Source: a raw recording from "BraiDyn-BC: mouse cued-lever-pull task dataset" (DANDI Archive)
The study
The collection asks how cortex-wide activity relates to movement and to changes in behaviour as head-fixed mice learn, over 15 sessions, to pull a lever after a tone for water. The same mice were also imaged at rest and, after training, under anaesthesia with sensory stimuli.

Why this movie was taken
It is one excerpt of a sensory-stimulation session, not chosen for its content and possibly uneventful. Female mouse VG1-GC#54 (VGluT1-Cre::Ai162, 135 days old) is anaesthetised. GCaMP6s in excitatory neurons reports population calcium, not single cells, through the intact skull. Olfactory bulbs are at top, visual cortex at bottom, left hemisphere on the left, though the picture may be rotated or mirrored. Left panel: blue-excited fluorescence, fixed contrast. Right panel: blue minus violet dF/F against each pixel's 25th percentile in this clip, -5.7% (black) to +19.6% (white); some blood-flow signal remains on vessels. Clip 0 to 59.4 s, 199 frames, about 0.3 s apart, each averaging 9 raw frames, so faster changes are blurred. Flashing light to the left eye: 3.8-4.8 and 33.8-34.8 s. Right-side stimulus (logged as whisker, type uncertain): 19.6-20.6 and 48.4-49.4 s. Motion-corrected by the authors; no bleaching correction. Spatial scale not recorded.

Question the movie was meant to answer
Does cortical activity change around each stimulus, where and when, and what does it do between stimuli?

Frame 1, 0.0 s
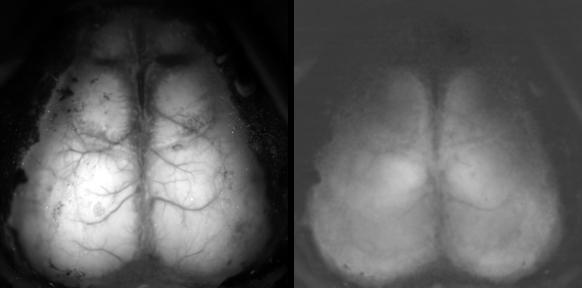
The excitatory neurons of this anaesthetised mouse's dorsal cortex are already active before any stimulus. GCaMP6s brightens when spiking and synaptic input raise their calcium, so each pixel pools many cell bodies, dendrites and axons. The two hemispheres flank the midline sinus, from the dim olfactory bulbs to the visual cortex at the back, and surface vessels show as dark branches because haemoglobin absorbs light.

Sensory signals normally reach cortex through thalamus, mostly crossing sides, and the corpus callosum links matching areas. Light to the left eye at 3.8 s should therefore favour right visual cortex, and the later right-side stimulus, if it is whisker touch, left barrel cortex. The test is whether such responses stand out from ongoing activity.

At present calcium is highest in paired patches beside the midline, probably medial somatosensory (limb or trunk) and neighbouring parietal cortex, stronger on the left. Posterior and lateral cortex is moderately raised, while anterolateral frontal cortex lies near baseline. This near-symmetry suggests a spontaneous, bilaterally coordinated active phase, as in the slow oscillations known under anaesthesia. One frame cannot show whether it is rising or falling, and uncorrected bleaching could inflate these early values slightly, though hardly in such regional patches.

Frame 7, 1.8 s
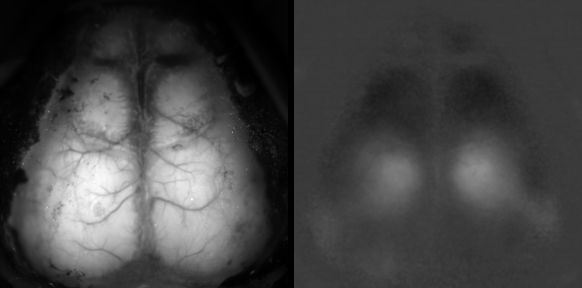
The cortex finishes one spontaneous active phase and starts a second, more local one, all before the first light flash. The opening activity was still rising: calcium peaks across nearly the whole dorsal cortex at 0.3 s, then drains almost to baseline by 1.2 s. Such a fast, shared fall suggests that excitatory neurons stopped firing together, as in an Up-to-Down transition, with GCaMP6s's slow decay trailing the real silence. Bleaching cannot explain this rise and fall.

A new round focus then appears in right medial parietal or limb/trunk somatosensory cortex at 1.2 s. Its left counterpart brightens by 1.5 s and nearly matches it at 1.8 s, with weaker activity in posterolateral cortex, clearest on the right. Callosal axons may recruit the left side, or shared thalamic drive may reach it later. Frontal cortex meanwhile sinks below its baseline, probably a quiet state, though residual blood-flow signal could contribute.

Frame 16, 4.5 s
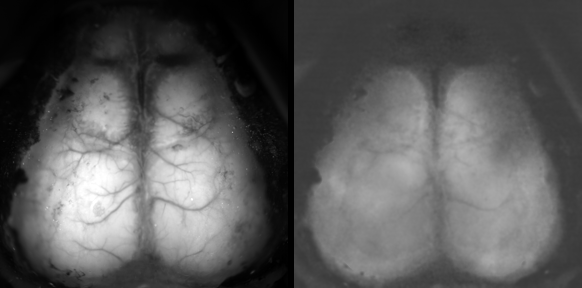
The excitatory neurons drop into a near cortex-wide quiet state, then launch a new bilateral active phase that begins before the light. The paired medial foci fade by 2.4 s and are almost gone by 2.7 s, when most of the cortex lies below baseline. This resembles a Down state, with GCaMP6s decay lagging the silence. Calcium has returned to about baseline by 3.0 s and is raised over both hemispheres, including frontal cortex, at 3.6 s. The flash at 3.8 s therefore cannot have started this wave.

The light probably shaped it, though. A lateral patch of posterior cortex, probably visual, lags on both sides from 3.3 s, and posterior calcium even slips a little on both sides at 3.9 s. At 4.2 s, about half a second after light onset, right visual cortex jumps by about 3 percentage points of dF/F against about 1 on the left, and it stays the stronger side at 4.5 s while the two frontal cortices nearly match. A sudden, local, right-sided step fits crossed input from the left eye through thalamus. One trial on top of an ongoing wave cannot exclude an uneven spontaneous spread.

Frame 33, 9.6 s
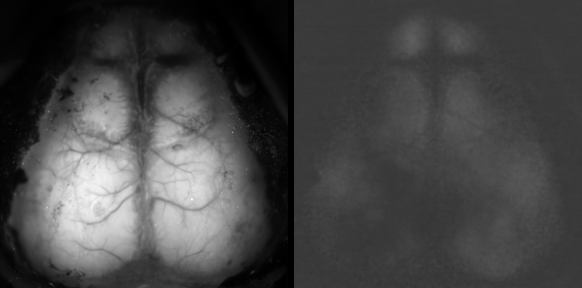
The visual cortex now separates from the shared rhythm, most strongly on the right, which makes a contribution from the flash to the left eye more likely. Calcium falls on both sides to 5.1 s. At 5.4 s medial cortex is still falling, but the posterior margin and frontolateral cortex of both hemispheres rise again, so a new active phase starts at the edges. It covers both hemispheres by 6.3 s, when right visual cortex exceeds the left by about 4 percentage points. That asymmetry fits crossed thalamic input, with callosal or shared drive on the left. The maximum comes about 1.5 s after the light ends, so it is probably a late or rebound response amplified by an Up state, though one spontaneous event could look similar.

The right patch fades to 7.5 s. Another bilateral phase starts at 7.8 s and peaks at 8.4 s, with right visual cortex still about 3 percentage points above the left, then shifts toward frontal and lateral cortex by 8.7 s. Most cortex is near baseline by 9.6 s. The olfactory bulbs instead rise slowly from about 6.6 s and stay raised, suggesting a separate bulbar rhythm or residual blood-flow signal.

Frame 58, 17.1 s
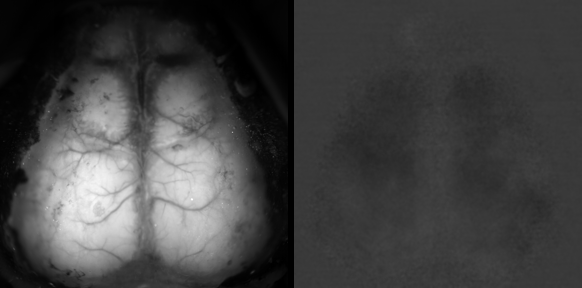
Without any stimulus, the cortex runs from a bilateral active phase into its deepest quiet state so far, then restarts from the front. At 10.8 s, excitatory neurons are active in frontal and medial somatosensory/parietal cortex on both sides. Calcium then climbs in paired anterolateral strips, probably lateral motor and face or mouth somatosensory cortex, to a peak at 11.7 s, while it drains from medial and posterior cortex to below baseline. Because the strips gain as their neighbours lose, their neurons fired more late in the phase rather than simply shutting down last.

The strips fade by 13.2 s, and at 14.7 s both hemispheres are far below baseline, lowest medially. Raw fluorescence dims too, as expected if a prolonged Down state let GCaMP6s calcium decay further than in earlier pauses; residual blood absorption could deepen it. Anterolateral frontal cortex recovers first, at 15.3 s. Medial somatosensory and visual cortex follow 0.3-0.4 s later, and both hemispheres are broadly raised by 15.9-16.2 s. This suggests an Up transition travelling backward, matched across the midline. By 17.1 s calcium is slightly below baseline.

The olfactory bulbs stay raised through 13.2 s while cortex falls silent, then fade, which strengthens the case for a separate bulbar rhythm.

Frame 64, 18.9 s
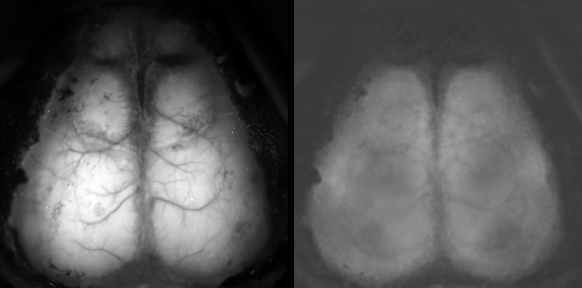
The cortex sinks into another quiet state, then launches an active phase that sweeps from front to back, finishing its spread before the right-side stimulus at 19.6 s. Calcium drains bilaterally to 18.0 s, lowest in the paired medial somatosensory/parietal patches and deeper on the left. By then anterolateral frontal cortex is already recovering. At 18.3 s frontal cortex and lateral strips are active on both sides, and by 18.6 s nearly the whole cortex is. In other work, slow waves often start frontally and spread backward, probably through corticocortical axons, with callosal or thalamic coupling keeping the hemispheres matched.

The medial patches and a posterolateral pair, probably primary visual cortex, lag and stay relatively dim at 18.9 s. Local circuits there may leave the Down state later. Because the visual lag recurs without light, the one at 3.6 s was probably also intrinsic. The olfactory bulbs do not join the wave. The coming stimulus will probably meet already active cortex, making any added response harder to isolate.

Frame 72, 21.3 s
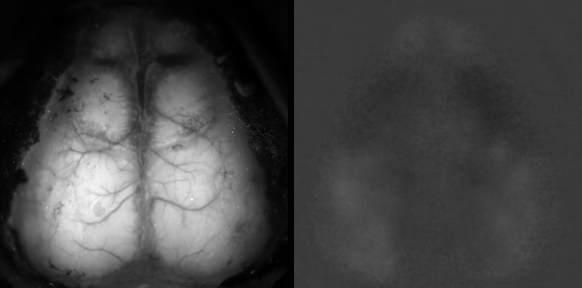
The active phase that began before the right-side stimulus completes its front-to-back spread, and calcium starts to collapse while that stimulus is still on. At 19.2 s, before stimulus onset, anterolateral frontal cortex is already fading, while midline frontal, medial parietal and the late visual areas strengthen. Calcium peaks around 19.8-20.1 s in medial somatosensory/parietal and posterolateral cortex of both hemispheres.

At 20.1 s, about half a second after stimulus onset, left lateral somatosensory cortex, probably including the barrel field, still gains slightly while its right counterpart falls. The left side then leads by about 2 percentage points and stays raised longest. This fits crossed input from right whiskers to left barrel cortex. However, the excess is broad, reaching probable visual cortex, and joins a wave already under way, so an uneven spontaneous Up state explains this single trial equally well.

Posterior medial cortex, probably retrosplenial, dims by 20.1 s, and the whole cortex is falling by 20.4 s but is still raised when the stimulus ends at 20.6 s, partly through slow GCaMP6s decay. At 21.3 s only weak lateral and posterior remnants persist, with frontolateral cortex below baseline, as if silence follows the wave's path. The olfactory bulbs rise slightly from 20.4 s, opposite to cortex.

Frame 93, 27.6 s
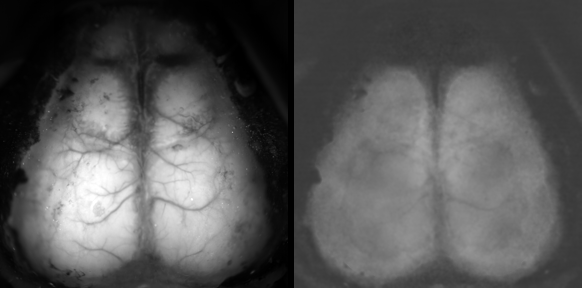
The cortex repeats, without a stimulus, a sequence seen earlier: activity retreats into anterolateral cortex, a deep silence follows elsewhere, then the cortex restarts from the front. After a cortex-wide quiet state that bottoms at 22.8 s, excitatory neurons are active posteriorly and medially at 23.4 s, with a right medial parietal focus, while frontolateral cortex stays near baseline. By 24.6 s frontal and lateral somatosensory cortex dominate and posterior cortex has dimmed. This back-to-front shift reverses the 18-20 s wave, so the direction is not fixed.

The paired anterolateral strips gain calcium until about 25 s while other areas lose it, and by 25.5 s only they remain active. They dip to about baseline at 26.1 s, as medial somatosensory/parietal calcium sinks nearly as low as in the 14.7 s silence. The strips then rise again at 26.4-26.7 s, before medial and visual cortex, which follow by 27.0 s. At 27.6 s both hemispheres are raised, with somatosensory patches slightly dimmer. The strips paused only briefly yet restart first, so recovery time from potassium currents and synaptic depression cannot alone set the order; stronger local excitability or thalamic drive probably contributes.

The olfactory bulbs sit near or slightly below baseline throughout, so they do not reliably rise when cortex falls silent.

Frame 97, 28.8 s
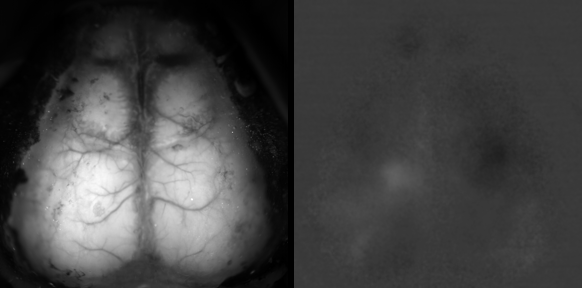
The cortex-wide Up state collapses within about a second, and a small group of left-hemisphere neurons then activates alone, with no stimulus present. Frontolateral and lateral somatosensory cortex drain first, already dimmer at 27.9 s, while midline frontal/parietal and posterior cortex hold on until 28.2 s. Most of the cortex is near baseline by 28.5 s. The right somatosensory patch, among the weakest participants at 27.6 s, sinks furthest, perhaps because its neurons fired least or stopped early.

An oblique strip in left posterolateral cortex, probably in or beside visual cortex, outlasts the general fall and is still faintly raised at 28.8 s. Separately, a left medial parietal or limb/trunk somatosensory focus appears at 28.5 s and strengthens by 28.8 s, so it is new firing rather than slow GCaMP6s decay. Its right counterpart stays at or below baseline. At 1.2 s a similar focus began on the right, so either hemisphere can apparently lead. Callosal or thalamic coupling has not yet recruited the other side, possibly because neurons there are still in a Down state.

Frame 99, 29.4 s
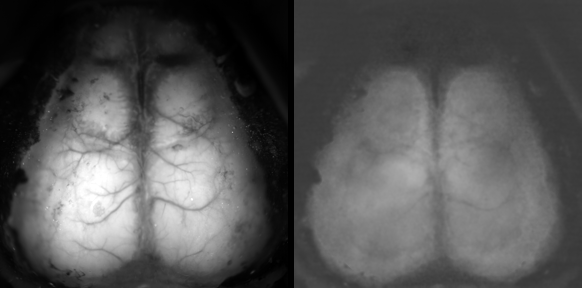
The excitatory neurons of both hemispheres enter a new cortex-wide Up state, and the lone left medial parietal or limb/trunk somatosensory focus leads it. By 29.1 s calcium is raised from frontal to visual cortex on both sides, and it climbs further by 29.4 s. The focus remains the strongest site, widening toward the midline and posterolaterally.

The focus may have ignited the rest through corticocortical and callosal axons. However, frontal and posterior cortex rise together within one frame, so a spreading wave cannot be told from shared thalamic drive arriving after an unrelated local event.

Right medial parietal cortex does now join, more weakly, so its silence at 28.8 s was a delay. The right somatosensory patch that had sunk deepest starts from the lowest level and stays relatively dim, as does a smaller left one, probably because their neurons recover later or are recruited less. The olfactory bulbs stay out. With no stimulus present, this is intrinsic activity.

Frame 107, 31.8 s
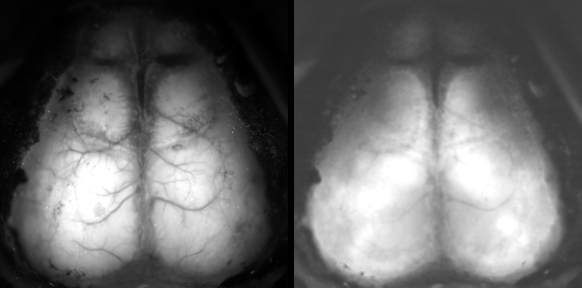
The excitatory neurons build the strongest active phase so far, two seconds before the next flash, by prolonging the current Up state and re-entering it at the back. By 30.0-30.3 s posterior cortex, probably visual and retrosplenial, loses about half its calcium signal while frontal, medial parietal and left posterolateral cortex stay active. It rises again by 30.6 s, so one region can pause briefly inside a shared Up state. Renewed firing then probably stacks on slowly decaying GCaMP6s signal, and by 31.8 s the medial parietal/somatosensory patches saturate the display.

The right patch, weak at 29.4 s, nearly matches the left by 31.8 s, as callosal or shared thalamic drive could produce. Anterolateral frontal cortex meanwhile fades on both sides, and the bulbs rise slightly.

A compact right posterolateral focus, probably in or beside visual cortex, is distinct by 31.5 s and brightens without light. Yet right visual cortex as a whole does not exceed the left here, whereas it led by about 4 percentage points at 6.3 s. The new focus therefore only modestly weakens the case that the earlier excess was light-driven.

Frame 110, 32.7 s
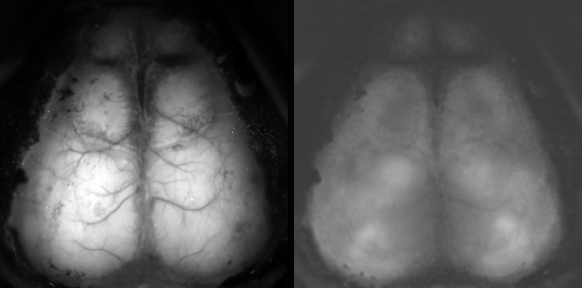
The excitatory neurons end their strongest active phase together, with posterior cortex peaking last. At 32.1 s the medial parietal/somatosensory patches and midline frontal cortex are already fading, but the right posterolateral focus brightens further and a matching left one becomes distinct. The paired foci probably lie in or beside visual cortex and, without light, suggest callosal or shared thalamic drive to matching areas.

Calcium then falls across both hemispheres by 32.4 s and further by 32.7 s. The shared, rapid drop suggests that firing largely stopped, as at an Up-to-Down transition. Cortex nevertheless remains modestly above baseline, with remnants where activity was strongest, so slow GCaMP6s decay probably still masks the silence. Anterolateral frontal cortex, which had quieted first, does not sink further and may be recovering slightly. The bulbs stay mildly raised.

If this decline continues, the flash at 33.8 s may meet quieter cortex than the first one did.

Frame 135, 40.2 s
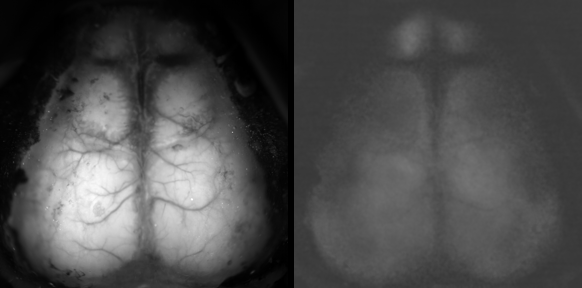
The second flash reaches a much quieter cortex than the first, and a posterior-led active phase begins while the light is still on. At 33.6 s most cortex is near baseline, with weak posterior remnants. The posterior rim starts to rise at 33.9 s. At 34.2 s calcium jumps in posterior and midline cortex, by about 4.4 percentage points in right visual cortex against 3.0 on the left, and frontolateral cortex joins from 34.5 s. Flash-evoked slow waves in other anaesthetised mice likewise start in visual cortex and spread forward (PMC9722264), and a right-sided step also came at 4.2 s, at a similar delay. The light therefore probably triggered this phase through crossed thalamic input, although one spontaneous posterior-led wave could look alike.

The right excess is brief, and the left posterior margin becomes stronger from 34.8 to about 35.7 s. After a dip at 35.4 s, activity regrows from paired posterolateral foci and peaks across both hemispheres at 37.2 s, with right visual cortex again slightly ahead and a left excess in lateral parietal cortex. A dip and posterior regrowth followed the first flash too.

A trough at 38.7 s and another bilateral phase at 39.6 s follow, and calcium is falling at 40.2 s. Meanwhile the olfactory bulbs rise, more on the left, out of step with cortex.

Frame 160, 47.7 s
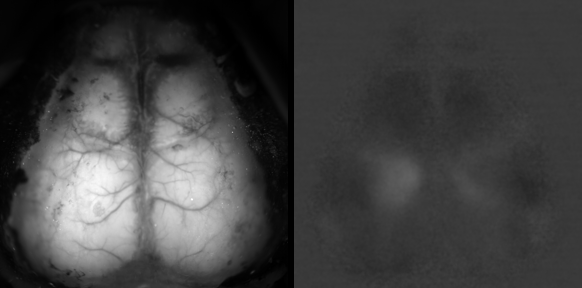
The excitatory neurons keep alternating between shared activity and silence without a stimulus, then leave a left-sided focus active just before the next one. Both hemispheres are active at 41.4 s, strongest in right medial somatosensory/parietal cortex, and quiet at 42.6 s. A new phase starts in posterior cortex at 42.9 s, first on the left, and spreads forward by 43.8 s. At 45.3 s calcium falls below baseline, deepest in the left somatosensory patch, while anterolateral cortex, active last, is spared. Nearly all cortex is active again by 46.5 s, with the somatosensory patches dimmer.

That left patch falls to baseline with its neighbours by 47.4 s, then rises alone to about 3% by 47.7 s, with a weaker right strip. Its neurons therefore fired anew, probably because they had taken little part in the previous Up state and were less fatigued. A similar order at 25.5-28.8 s suggests a recurring intrinsic sequence. This focus precedes the right-side stimulus at 48.4 s, so later left-sided excess need not be sensory.

The bulbs stay raised through 42.6 s, then fade to baseline by 46.5 s while cortex keeps cycling.

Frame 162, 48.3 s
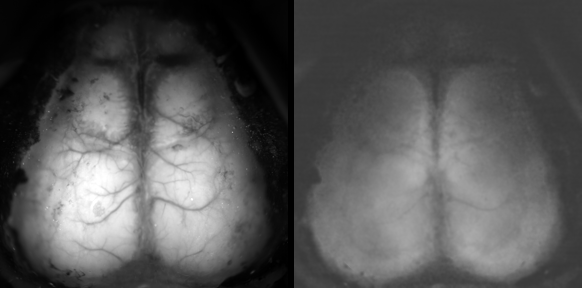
The excitatory neurons enter another cortex-wide Up state, which begins before the right-side stimulus at 48.4 s and again follows a left medial parietal/somatosensory focus. By 48.0 s that focus has brightened toward the midline and the right oblique strip has strengthened, while midline frontal and posterior cortex rise on both sides. Anterolateral frontal cortex is still low then and joins, more weakly, by 48.3 s, when posterior and medial cortex are strongly active and the focus barely stands out.

The same order occurred at 28.8-29.4 s, which strengthens the idea that this focus often heralds, and perhaps ignites, a global Up state. However, distant posterior cortex rises in both hemispheres within one frame rather than in a ring around the focus, so shared thalamic drive remains possible.

The latest frame's averaging could overlap stimulus onset, but the spread was already under way. As at 19.6 s, the stimulus therefore arrives on active cortex, which could mask a left barrel response.

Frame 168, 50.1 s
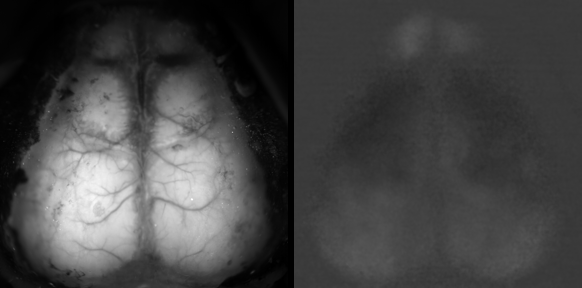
The Up state already under way at the right-side stimulus strengthens and then starts to collapse while that stimulus is still on. Frontal excitatory neurons join more strongly by 48.6 s, and calcium peaks around 48.6-48.9 s. Both hemispheres fall together from 49.2 s, reaching near baseline by 49.8 s, just after the stimulus ends; by 50.1 s frontolateral cortex is below it and only weak posterior remnants persist.

At 48.9 s left lateral somatosensory cortex, probably including the barrel field, gains about twice as much as the right, and left posterolateral cortex keeps an excess at 49.2 s, while a right posterior patch, probably visual cortex, fades early. The left-sided step after the 19.6 s stimulus came at the same delay of about half a second, so crossed thalamic input to left barrel cortex becomes more plausible. However, the excess is broad, largest in probable visual cortex, and follows a left focus that preceded the stimulus, so intrinsic asymmetry remains possible.

The olfactory bulbs rise from 48.6 s, more on the left, and stay raised as cortex quiets. They rose after the first right-side stimulus too, but also without one, so a link is only possible.

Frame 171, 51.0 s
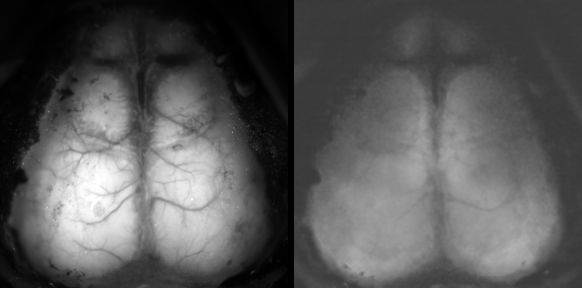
The excitatory neurons start a new bilateral Up state about a second after the right-side stimulus ends, and it spreads from posterior and midline cortex into frontolateral cortex. At 50.4 s calcium rises first in posterior cortex, probably visual, and along the midline, with right visual cortex leading the left by roughly 1-2 percentage points, while frontolateral cortex is still below baseline. By 50.7 s medial frontal cortex strengthens, and by 51.0 s frontolateral cortex has joined on both sides. The right somatosensory patch lags. Such staggered recruitment over about 0.6 s fits a wave carried by corticocortical axons, with callosal or thalamic coupling matching the hemispheres.

The left medial parietal/somatosensory area becomes bright only by 51.0 s, so it does not lead this Up state. No early left barrel focus appears, arguing against a delayed whisker response. Because a right-biased posterior lead occurs here without light, the similar start at 34.2 s, during the second flash, is not proof of a visual response by itself. The bulbs stay modestly raised.

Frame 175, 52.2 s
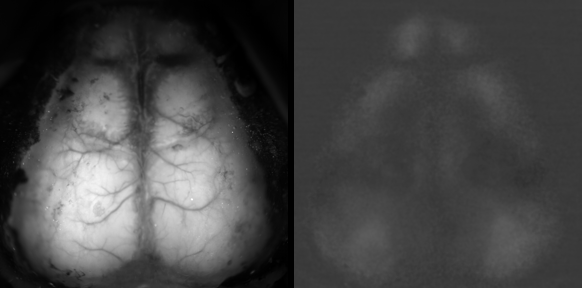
The excitatory neurons finish this Up state within about a second, and different areas leave it at different times. Calcium peaks near 51.3 s, as medial parietal/somatosensory cortex strengthens and a posterolateral pair, probably in or beside visual cortex, emerges. By 51.6 s both hemispheres are falling, with posterior midline cortex, probably retrosplenial, dimming ahead of the lateral patches. By 52.2 s most cortex is at or slightly below baseline, and only the posterolateral pair and anterolateral strips remain modestly raised.

The posterolateral remnants could partly be slow GCaMP6s decay from a high peak. The anterolateral strips were weaker than medial parietal cortex at 51.3 s yet outlast it, so their neurons probably joined late and stopped firing late. Paired posterolateral foci also appeared without light at 32.1 s, again pointing to intrinsic, bilaterally coupled activity. The olfactory bulbs stay raised, more on the left, while cortex goes quiet.

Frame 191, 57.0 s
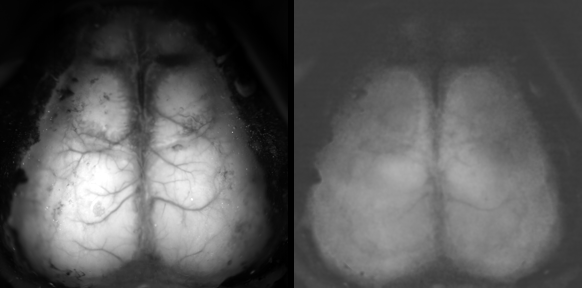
The excitatory neurons pass through two bilateral Up states without a stimulus, and the medial somatosensory/parietal patches switch from weak participants to leaders. After a quiet state at 53.1 s, nearly all cortex is active by 53.7 s, but these patches stay dimmer. They are still below baseline at 54.6 s, when the rest has fallen back near it, and are lowest, especially on the left, in the deep cortex-wide silence at 55.5 s.

By 56.1 s the same paired patches stand out above mostly near-baseline cortex, and at 57.0 s they remain the strongest sites in a new global Up state. Having fired little in the previous Up state, their neurons probably had more time to recover from potassium currents and synaptic depression, making them readier to restart. Thalamic drive could also select them.

Both sides lead here, so the left-sided lead at 28.8 and 48.0 s is not a fixed rule. The bulbs fade towards baseline by 55.5 s and do not join.

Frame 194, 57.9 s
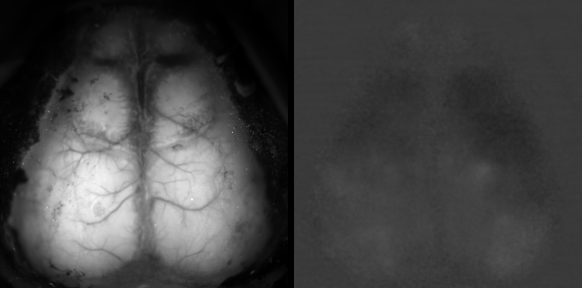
The excitatory neurons of both hemispheres end this Up state within about a second, and silence spreads broadly from frontolateral to posterior cortex. Frontolateral calcium is already dropping at 57.3 s, more on the right, while the paired medial somatosensory/parietal patches and posterior cortex stay clearly raised. By 57.9 s frontolateral cortex is below baseline, deepest on the right, and posterior cortex is only slightly above it. The frontolateral neurons were among the weakest participants at 57.0 s, so they probably received less recurrent drive and stopped sooner.

The left medial patch, a leader at 56.1 s, fades into its surroundings, so leading an Up state does not mean outlasting it. On the right, a compact focus remains at the patch's lateral edge, away from its earlier brightest part. Uniform GCaMP6s decay would not shift the peak this way, so a few neurons there probably fired longer. Weak posterolateral remnants persist on both sides, again without light. The olfactory bulbs barely change.

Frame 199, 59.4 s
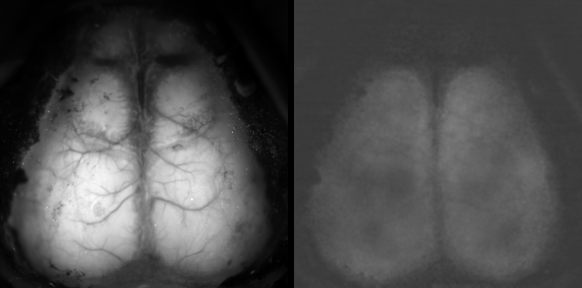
The excitatory neurons pass through a brief, shallow quiet state and start another bilateral Up state, about nine seconds after the last stimulus ended. At 58.2 s posterior cortex has joined the silence and the right focus is fading. By 58.5 s frontal cortex leads on both sides, with a weaker rise along the lateral and posterior margins; nearly all cortex is active at 58.8 s and peaks near 59.1 s.

The right somatosensory patch and the posterolateral pair lag. These areas outlasted the previous Up state, so their neurons are probably still refractory. At 59.4 s calcium is falling, most clearly in the left medial patch, which helped lead at 56.1 s. Such role swapping supports local fatigue and recovery, though changing thalamic drive could do the same. The olfactory bulbs stay out.

Across the clip, intrinsic Up and Down states dominate. The best candidates for sensory responses are the right-sided visual steps about half a second after both flashes and the left-sided lateral somatosensory steps after both right-side stimuli. With two trials each, averaging many more is needed to prove them.

